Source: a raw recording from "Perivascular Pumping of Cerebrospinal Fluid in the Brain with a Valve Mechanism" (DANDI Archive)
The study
The authors image penetrating branches of the middle cerebral artery in living mice by two-photon microscopy, at 0 and 100 µm depth, and puff air on the whiskers to study functional hyperemia, the blood-flow response to neural activity. They ask how arterial wall motion might move cerebrospinal fluid along the spaces around these vessels.

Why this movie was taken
It is one of many recordings in the collection, not chosen for what it shows, and may be uneventful. It is recording 7 of male C57BL/6JRj mouse 310, 104 days old, at 0 µm, the upper plane. FITC dye in the blood makes vessel lumens bright; the vessel wall and the fluid around it are not labelled. The round profile near the centre is the penetrating artery in cross-section; the other vessels are not named. There is one grayscale panel with fixed contrast (gamma 0.8), enlarged 3x. Baseline is 0 to 30 s, air puffs 30 to 60 s (protocol timing), no stimulus 60 to 91 s. Each of the 180 frames averages 30 raw frames (about 0.5 s), so heartbeat pulsation is not resolved. Motion and bleaching are uncorrected, comb-like edges are a scan artefact, the scale is not recorded, and the picture may be rotated or mirrored.

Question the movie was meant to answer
Does the width of the artery's lumen change across baseline, whisker stimulation and the period afterwards, and if so when and how?

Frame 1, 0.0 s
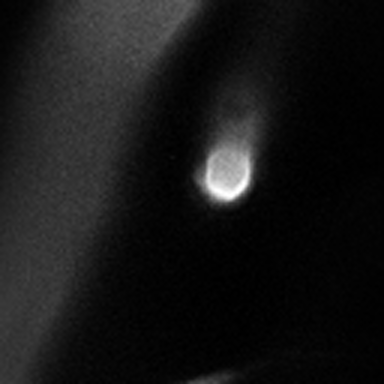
The penetrating artery carries blood from the pial surface down into the cortex, and here it is at rest in the baseline period, cut across at the upper plane. FITC in the plasma fills its rounded lumen, while a fainter extension to one side is probably the artery bending into or out of the plane. The lumen edge is brightest along the side opposite that extension; flowing red cells exclude the dye and tend to keep to the centre, so a plasma-rich layer beside the endothelium could explain this, though an obliquely cut wall could too. A small bulge on one flank may be a branch origin. The broad, dimmer vessel nearby is probably a surface vein, and part of another vessel lies at the field's edge.

Unlabelled smooth muscle encircles the artery and holds it partly constricted. In other work, active neurons, astrocytes and endothelium send signals that relax this muscle within a second or two, widening the lumen and raising flow. Outward wall motion could then displace fluid in the dark perivascular space, which cannot be seen directly here. Whisker puffs from 30 s will test this coupling. A single frame gives a starting width but says nothing yet about spontaneous vasomotion, the slow rhythmic changes in muscle tone.

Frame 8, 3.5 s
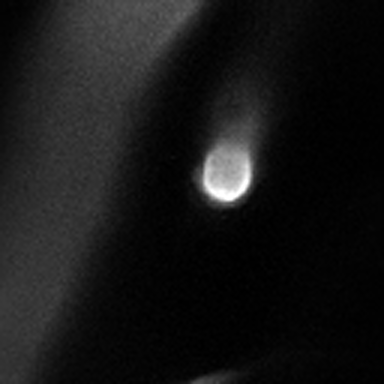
The artery is dilating spontaneously, well before any whisker puff. Its lumen holds nearly steady until about 2 s, then widens over the next second and a half, ending roughly 5% wider than at the start, and a little more than that toward its brightest end. The flank bearing the small bulge moves outward most, while the opposite flank and the brightest end of the rim shift less. The neighbouring large vessel stays almost in place, so bulk tissue movement is unlikely to explain the widening, though a slight focus change through this obliquely cut artery could contribute.

Smooth muscle in the wall is probably losing tone as its calcium falls, letting blood pressure push the wall out. In other work, such relaxation occurs in vasomotion at around 0.1 Hz, or follows spontaneous neural activity or arousal; these frames cannot separate them. The uneven expansion might reflect tethering on one side. The baseline is therefore already moving, so any puff response must be judged against this drift.

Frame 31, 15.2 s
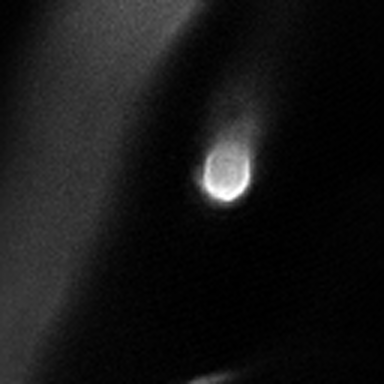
The artery is slowly constricting again, so its smooth muscle is probably regaining the tone it had just lost. The lumen stays near its new width until about 5 s, then creeps inward with only a small further loss until about 12 s and a clearer one after that. By 15.2 s it has lost about 3% and stands only about 2% wider than at the start: more than half of the early gain is gone. The opposite flank draws back most while the flank with the small bulge largely keeps its outward position, and the neighbouring large vessel shows no matching change in calibre.

A regular 0.1 Hz oscillation should have completed a full swing within this interval, so a quick opening followed by a slow, ten-second closing looks less like one vasomotion cycle. A brief dilator signal, perhaps from a moment of arousal or neural activity, followed by slow recovery of tone fits better, although a gradual focus shift through this oblique artery could add to it. Wall motion this slow should displace little perivascular fluid.

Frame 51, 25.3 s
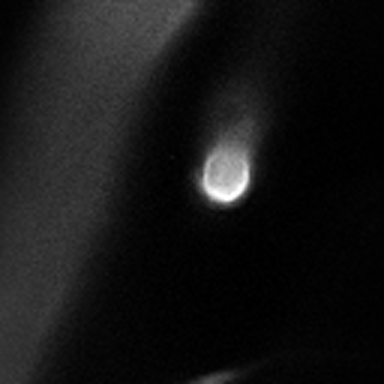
The artery is nearly still through the late baseline, close to its starting width, so its smooth muscle is probably holding a steady tone. Between 15.2 and about 23 s the lumen stays about 2% wider than at the start with no slow swing in and out, and it then loses about 2% more by 25.3 s. No strong 0.1 Hz vasomotion appears, although swings of a percent or so could be missed.

The late narrowing lies mainly at the lumen's end nearest the faint extension, while the middle of the lumen barely changes. The rim also curves a little further round toward the extension, the vessel at the field's edge shows more of its length, and the margin of the probable vein retreats slightly. The tissue has therefore probably shifted slightly in depth, which fits slow brain movement or focus drift better than a change in wall tone. The early spontaneous dilation has essentially worn off, so the artery approaches the puffs with most of its room to dilate restored.

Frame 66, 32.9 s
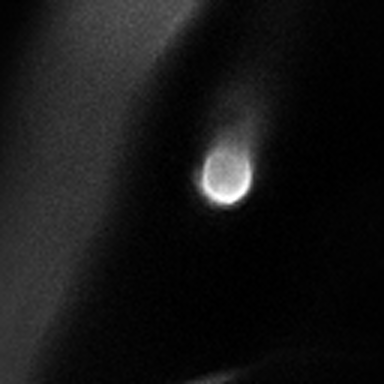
The artery is dilating again, by roughly 6–7%, and the widening begins before the puffs. Its lumen is steady until about 27.4 s, opens by about 4% within roughly a second, then gains only a further percent or two, with no clear jump as the puffs nominally start at 30 s; the last small steps come just before 32.9 s. The flank bearing the small bulge moves out in the first step, the bulge with it, and then holds. The opposite flank moves out more gradually, and the brightest end of the rim also advances. The wall therefore yields on all visible sides, so fixed tethering on one side now looks less likely.

Smooth muscle is probably relaxing again, much as it did near 2–3 s. Because onset precedes the nominal puff time by more than 2 s, spontaneous neural activity, arousal or slow vasomotion probably started it. Functional hyperemia may be adding to it by the end, since in other work such responses appear within a second or two of stimulation, but the two cannot be separated yet. The neighbouring vein keeps its width, so a depth change is an unlikely main cause.

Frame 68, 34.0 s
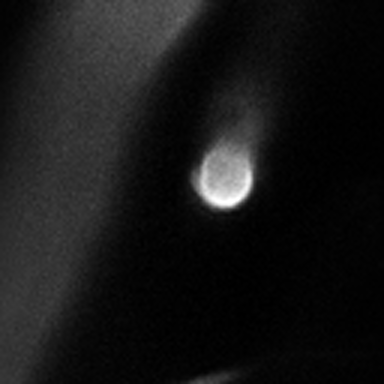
The artery is now dilating quickly, and this is the first widening whose timing fits functional hyperemia. Its lumen gains roughly 7% in about 1 s, with most of it in the second half-second step, faster than any widening so far. The brightest end of the rim and the bulge-bearing flank move outward most, and the opposite flank only a little.

The speed-up comes about 3 s after nominal puff onset. Dilator signals from whisker-driven neurons and their neighbours have probably relaxed the smooth muscle further, on top of the smaller relaxation that preceded the puffs, although arousal caused by the puff could do the same.

The margins of the neighbouring vein begin to spread apart at the same moment, by about 3%. Tissue may therefore be moving in depth as vessels fill, which could add to the apparent widening of this oblique artery. The bulge is carried outward with the wall and brightens strongly, consistent with a branch origin filling or coming into the plane. Such fast wall motion should push on the perivascular fluid, but that fluid remains unseen.

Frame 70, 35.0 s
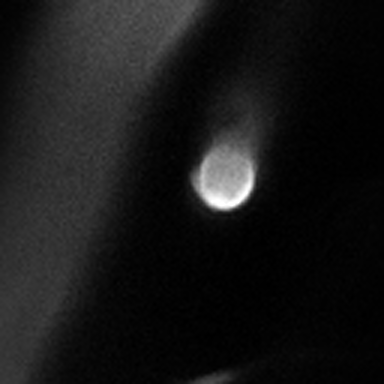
The artery keeps dilating, but the widening is running out. Its lumen gains about another 5% in a second, most of it in the first half-second step, making about 12% in the two seconds since 32.9 s. Smooth muscle is probably still relaxed by dilator drive from the puffs, although arousal remains possible. If the vessel widens similarly along its length, this last step alone would lower its resistance by about a sixth, because resistance falls with the fourth power of width.

The opposite flank and the brightest end of the rim move outward by similar amounts and the bulge-bearing flank about half as far, so the wall expands on all visible sides.

The probable vein widens too, by a further 2%, with both margins moving outward. Veins generally dilate more slowly than arteries, so a small depth shift, as the brain swells with blood, may explain this better than venous relaxation. The dimming of the artery's faint extension and of its lumen core would fit such a shift, which could add to the apparent arterial widening. It would not readily produce so even an outward movement of the wall.

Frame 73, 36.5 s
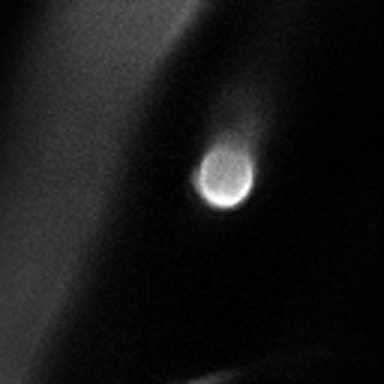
The artery has stopped dilating and is beginning to ease back, so the dilator drive on its smooth muscle has probably passed its peak. The lumen is widest at 35.0–35.5 s, then narrows by about 2–3% by 36.5 s. That is small, but larger than the frame-to-frame scatter, and most of the widening gained since 32.9 s remains while the puffs nominally continue.

In awake mice, 30 s of whisker puffs gives an arteriolar peak within the first 5 s and then a further climb while stimulation lasts, whereas under anaesthesia an initial rise is followed by a plateau (PMC9780254). The timing of this peak fits the early component; what follows cannot be judged yet.

The brightest end of the rim draws inward steadily and the opposite flank a little, while the bulge-bearing flank holds. The vein keeps its new, wider outline, so the tissue has not simply shifted back, and some true constriction is likely. With the wall slowing and reversing, its push on the unseen perivascular fluid should have eased.

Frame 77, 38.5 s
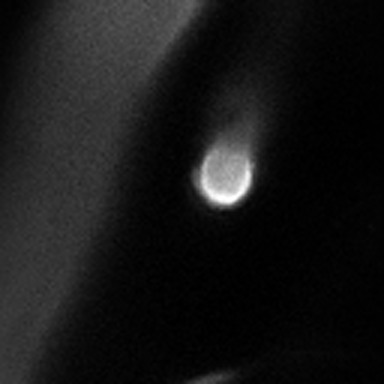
The artery is now clearly constricting while the puffs nominally continue, so its smooth muscle is probably regaining tone. Its lumen narrows by about 5% in two seconds, in steps that all run the same way. It is now about 7–8% below its peak at 35.0 s, and roughly two-thirds of the fast widening has been lost.

Fading dilator signals or neuronal adaptation could let the muscle contract again after an early peak. A brief arousal response to puff onset or a vasomotion swing fits as well.

Both flanks move inward by similar amounts and the brightest end of the rim by more, with the bulge following the wall. The probable vein meanwhile keeps nearly all of its added width. Movement of the wall on all visible sides, while its neighbour holds, supports true arterial constriction over tissue shift. Inward wall motion could draw perivascular fluid back, but that remains unseen.

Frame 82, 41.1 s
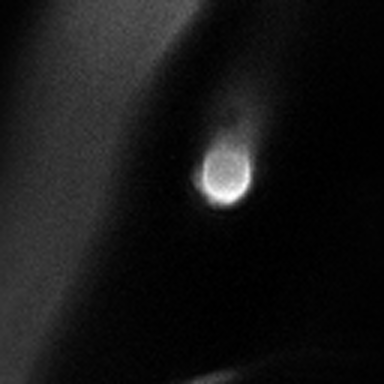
The artery keeps constricting, and its smooth muscle has probably regained most of the tone it lost after puff onset. The lumen narrows by about another 4%, in small steps of about a percent that all run the same way. It is now about 11% below its 35.0 s peak and close to its 32.9 s width, so the fast widening is essentially gone while the puffs nominally continue. A lower plateau under sustained stimulation has not appeared yet; fading dilator drive, a brief arousal response or a vasomotion swing all still fit.

Both flanks and the brightest end of the rim move inward, which supports true constriction over sideways tissue movement. The bulge's outer edge moves in with the wall and the bulge goes on dimming, as expected of a branch origin that follows its parent vessel, though a depth change could dim it too. The vessel at the field's edge shows slightly more length, so a small depth shift may contribute. The retreating wall should leave more room for the unseen perivascular fluid.

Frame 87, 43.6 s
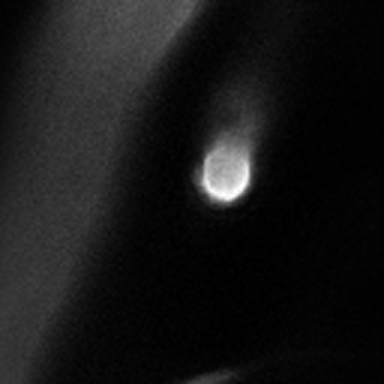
The artery's constriction has slowed almost to a stop, so its smooth muscle is probably settling at a tone close to that before the fast dilation. The lumen narrows by a further 2–3%, nearly all of it before about 42.5 s, and then holds to 43.6 s. It stays far below its 35.0 s peak and only about 3–4% wider than in late baseline while the puffs nominally continue, so any sustained dilation left over must be small. Awake mice typically show a second, growing dilation during 30 s of whisker puffs (PMC9780254); none has begun here. The end of a brief arousal response or a turning point in vasomotion would look the same as a response that adapts.

The brightest end of the rim draws in most, while both flanks nearly hold. The probable vein keeps its wider outline, so the movement of that end could be uneven contraction or a small shift of this oblique section. The nearly still flanks should now displace little of the unseen perivascular fluid.

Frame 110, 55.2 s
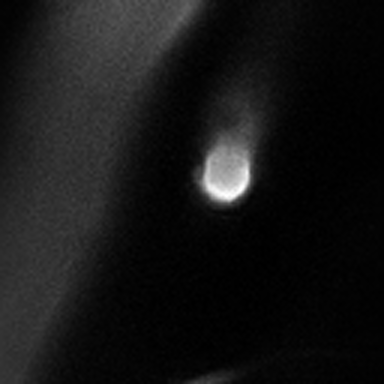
The artery goes on constricting very slowly and then settles, so its smooth muscle has probably regained the last of its earlier tone while the puffs nominally continue. The lumen holds until about 46 s, narrows by about 3–4% by 52 s, and is then nearly steady to 55.2 s, mostly through the bulge-bearing flank moving inward. It ends within a percent of its starting and late-baseline width, so no dilation is being sustained by the puffs.

A turning point in 0.1 Hz vasomotion should have brought renewed widening by now, so that reading is weaker. Dilator drive that adapted, or a brief arousal response to puff onset, fits better. In awake mice the late part of the response to 30 s of puffs depends on NMDA receptors and astrocyte calcium, and when NMDA receptors are blocked arterioles return to baseline soon after the early peak (PMC9780254). This artery's time course resembles that early component alone, though nothing here reports neurons or astrocytes.

The rim opens again toward the faint extension and the vessel at the field's edge dims, so a small depth shift may contribute. Such slow wall motion should displace little of the unseen perivascular fluid.

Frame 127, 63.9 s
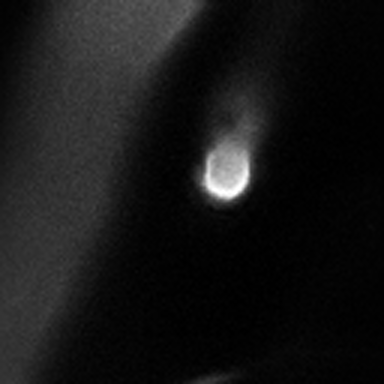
The artery shows no sharp response as the puffs nominally end. Its lumen is steady until about 59 s and then narrows by roughly 3% by 63.9 s, in small steps on both sides of 60 s, so the stimulus ending did not clearly trigger it. It is now 2–3% narrower than at the start of the recording, its smallest width so far. Smooth muscle is probably regaining a little tone. Removal of a small residual dilator drive from the puffs could do this, but so could slow spontaneous drift in tone.

The brightest end of the rim draws in most and both flanks slightly. The vessel at the field's edge dims by about a quarter from about 61 s and stays dim, and the faint extension stands out more sharply on one side. A small, lasting tissue shift through this oblique artery is therefore likely and may account for part of the change, although the neighbouring vein's margin barely moves. Such slow wall motion should displace little of the unseen perivascular fluid, far less than the dilation of 33–35 s.

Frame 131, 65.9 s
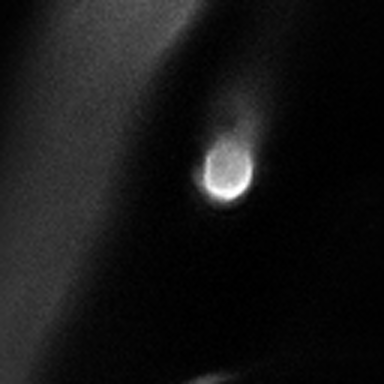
The artery is dilating again with no puffs running, so its smooth muscle is probably relaxing spontaneously. Its lumen is steady until about 64.4 s, then widens by roughly 7–8% by 65.9 s, most of it in the last second. This begins about 4–5 s after the nominal stimulus end, which is late for a direct response to the last puffs. Arousal, spontaneous neural activity or a vasomotion swing fits better; a delayed offset response is possible.

The speed is well over half that of the 33–35 s dilation, so that event's timing after puff onset is now weaker evidence for functional hyperemia: the artery can open quickly unprompted. One difference is that the neighbouring vein, which spread during the earlier event, keeps its outline here.

The flank opposite the bulge moves outward most and the bulge-bearing flank less, while the bulge brightens. The edge vessel regains most of the brightness it lost near 61 s, so the tissue is probably shifting back at the same time. That may explain the unevenness, but the lumen widens on both flanks, which favours true dilation. Outward wall motion should again push on the unseen perivascular fluid.

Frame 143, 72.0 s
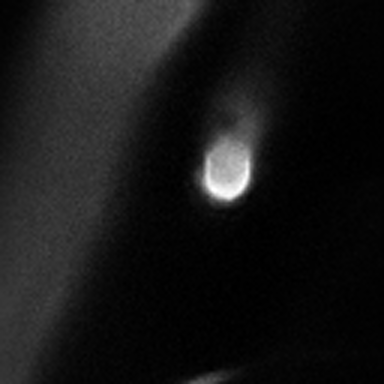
The artery is slowly constricting again after its unprompted dilation, so its smooth muscle is probably regaining tone. The lumen stays near its widest for about a second, then narrows by roughly 3–4% by 72.0 s in small uneven steps. About half of the preceding widening is therefore gone, and the artery has not yet returned to its width before the dilation.

The artery opened within about 1.5 s but is only half closed some 6 s later. The 33–35 s dilation also opened quickly and closed slowly, though it closed faster than this. Both fit a brief dilator signal followed by slower recovery of tone. Because this episode ran without puffs, the shape alone cannot show that whisker stimulation drove the earlier one; a brief arousal or a burst of neural activity could produce both.

The flank opposite the bulge retreats most, while the edge vessel shows slightly more length, so a small tissue shift probably contributes. The slow inward motion should draw unseen perivascular fluid back more gently than the dilation displaced it.

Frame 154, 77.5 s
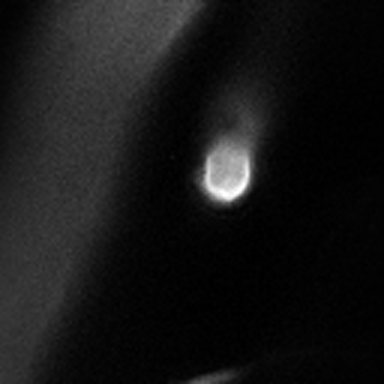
The artery's constriction has almost stopped, and its smooth muscle has probably regained most of the tone it lost in the unprompted dilation. Between 72.0 and 77.5 s the lumen narrows by only about 1–2%, without a renewed swing outward, and ends close to its width at the start of the recording. A regular 0.1 Hz vasomotion cycle should have brought another widening about 10 s after the 65.9 s peak, but none appears. That dilation therefore looks like an isolated event, more consistent with a brief arousal or burst of neural activity than with one beat of a rhythm, although irregular vasomotion remains possible.

The lumen's end nearest the faint extension draws in while the opposite, brightest end moves slightly outward, and the edge vessel shows more length. A small tissue shift explains this better than contraction. With the flanks nearly still, slow wall motion should displace little of the unseen perivascular fluid.

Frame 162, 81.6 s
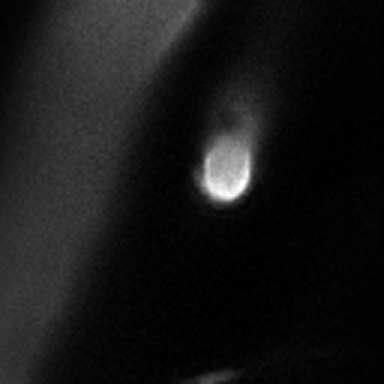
The artery creeps slightly narrower until about 79 s and may be starting another unprompted dilation at the very end. Its lumen loses about 1% and recovers it by 81.1 s, then widens by roughly 2–3% in the last half-second, more toward the faint extension and mostly on the bulge-bearing flank. If this is real, smooth muscle is probably relaxing again, more than 20 s after the nominal puff end, so spontaneous neural activity, arousal or irregular vasomotion would fit better than a stimulus response. A single step cannot yet show a dilation.

The lumen also reaches further toward the faint extension in the same step, and the edge vessel has dimmed and shortened somewhat. Such joint changes suggest a small depth shift through this oblique artery, which could contribute to the late widening too. Until that last step, slow wall motion should have displaced little of the unseen perivascular fluid.

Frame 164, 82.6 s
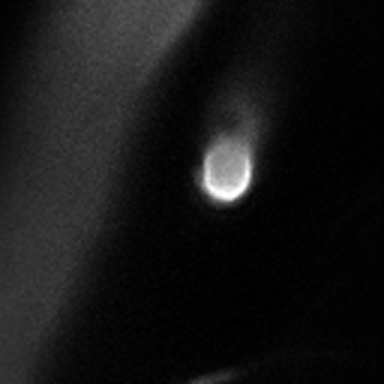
The artery is dilating again without puffs: the step just before 81.6 s continues, so its smooth muscle is probably relaxing further. The lumen widens by roughly another 2–5%, depending on the level measured, in both half-second steps, making about 5–7% since 81.1 s. That exceeds the frame-to-frame scatter and has built up over three successive frames, so it is a real dilation, slightly smaller than the one at 65.9 s. It comes more than 20 s after the nominal puff end, so spontaneous neural activity, arousal or irregular vasomotion remains likelier than a stimulus response.

Both flanks and the brightest end of the rim edge outward together while the vein shows no matching widening, which favours relaxation of the wall over sideways movement. The lumen core dims in this one frame and the edge vessel shows less of its length, so a small tissue shift through this oblique artery may still contribute. Any push on the unseen perivascular fluid should be weaker than during the faster dilation of 33–35 s.

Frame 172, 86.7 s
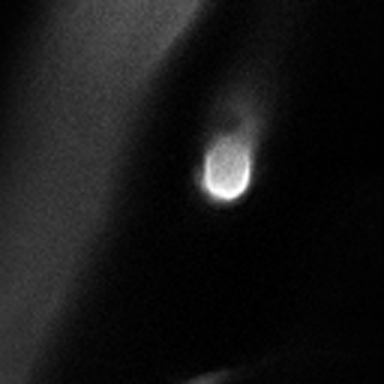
The artery is slowly giving back its late dilation, so its smooth muscle is probably regaining a little tone. The lumen narrows by roughly 3% between 82.6 and 86.7 s in small steps, and half or slightly more of the gain since 81.1 s is lost. Both flanks and the brightest end of the rim draw in slightly. A quick opening followed by a slower closing resembles the 65.9 s episode on a slightly smaller scale, and again no puffs are running, so brief arousal, neural activity or irregular vasomotion remains likely.

The lumen core is brighter relative to its rim than at 82.6 s, but it had returned to its usual level within a second, so it had only dipped briefly. No change in red-cell distribution needs to be invoked. The vein's margin barely moves, which supports a true if small constriction. Such slow wall motion should draw the unseen perivascular fluid back only gently.

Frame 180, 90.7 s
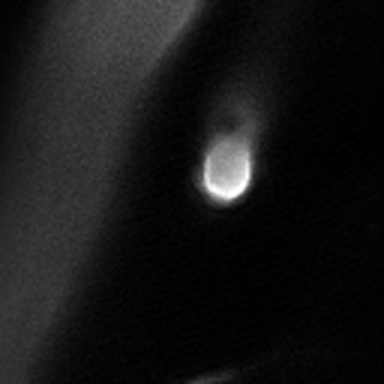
The artery ends the recording nearly still, so its smooth muscle is probably holding most of the tone it regained. The slow closing runs on to about 87.7 s. The lumen then widens again by about 2% within a second and wavers by a percent or so, ending about 3% wider than at the start of the recording. The change is too small and unsteady to count as another dilation, and neither flank moves consistently. Small differences in the brightness of the core and rim are no larger than those between single frames.

Over the whole recording, the lumen did change width. The fast widening at 33–35 s fits whisker-evoked hyperemia, but a smaller widening was already under way before the nominal puffs, and the response faded while they continued. Smaller dilations of about 5–8% also occurred without puffs. This single trial therefore cannot separate a stimulus response from spontaneous changes in tone or arousal, although only the 33–35 s event came with a clear, lasting spread of the neighbouring vein's outline. Those wall movements could have displaced perivascular fluid, but none was seen.

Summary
The penetrating artery feeds the cortex from the surface, and smooth muscle sets its width: when the muscle relaxes, blood pressure pushes the wall out. The artery widened by about 5% at 2–4 s, with no stimulus, and lost most of this gain over the next 10 s; by 25 s it was back near its starting width. A second widening of about 4% began at about 27.5 s, before the nominal puff onset at 30 s. Between 32.9 and 35.0 s the lumen gained another 12% or so, probably as dilator signals relaxed the muscle further, and the outline of the neighbouring vein spread by about 7% by 36 s. The artery narrowed steadily to about 42.5 s and was back at its starting width by 52 s, although the puffs nominally continued to 60 s. It reached its narrowest at about 64 s, widened by 7–8% at 64.4–65.9 s and took more than 6 s to close. A widening of about 5–7% at 81–83 s partly reversed. Slight tissue or depth shifts recurred. The wall movements could displace perivascular fluid, but that fluid was not visible.

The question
Partly answered. The lumen width clearly changes: it peaks at 35.0–35.5 s, nearly a fifth wider than at 0.0 s or in late baseline. The fast phase starts about 3 s after nominal puff onset and fits the early component of functional hyperemia. No dilation is sustained through the later puffs, and the end of the puffs brings no sharp change. In this recording alone the cause stays unresolved, because the artery was already widening before 30 s and dilated by 5–8% without puffs at 3.5, 65.9 and 82.6 s. Two other recordings of this mouse, one at each depth, show the same fast dilation starting at 32–33 s and peaking near 35 s, which makes a puff-linked response much more likely, through either whisker input or arousal. In a recording from another mouse the artery stayed wider throughout the puffs, so the early return here is not universal.

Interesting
1. The artery opens within 1.5–2 s but takes several times longer to close, both during the puffs (33–42 s) and without them (64–76 s). This could reflect a brief dilator signal followed by slow recovery of tone. I am fairly sure of the pattern, not of its cause. Repeated trials with pupil, whisker and neuronal calcium recording would test it.

2. The neighbouring vein's outline spread by about 7% as the artery dilated at 33–36 s and stayed wider afterwards, but did not clearly do so in the dilations without puffs. Another recording of this mouse shows the same spread at the same time. Blood filling the tissue may lift the vessels through the focal plane, or the vein may itself widen. Confidence is moderate for the observation and low for the cause; fast stacks would separate them. If it is a depth shift, part of the artery's apparent 12% gain is not dilation, although a round, closed section of the artery widened by a similar amount in the other recording.

3. After an early peak the artery returned to baseline while the puffs continued. Awake mice usually show a second, growing dilation during 30 s of puffs, which needs NMDA receptors and astrocyte calcium (PMC9780254). Its absence here could reflect adaptation, brain state or a response to puff onset alone. Confidence is moderate that the late phase is missing; astrocyte calcium imaging with a check on puff delivery would show why.

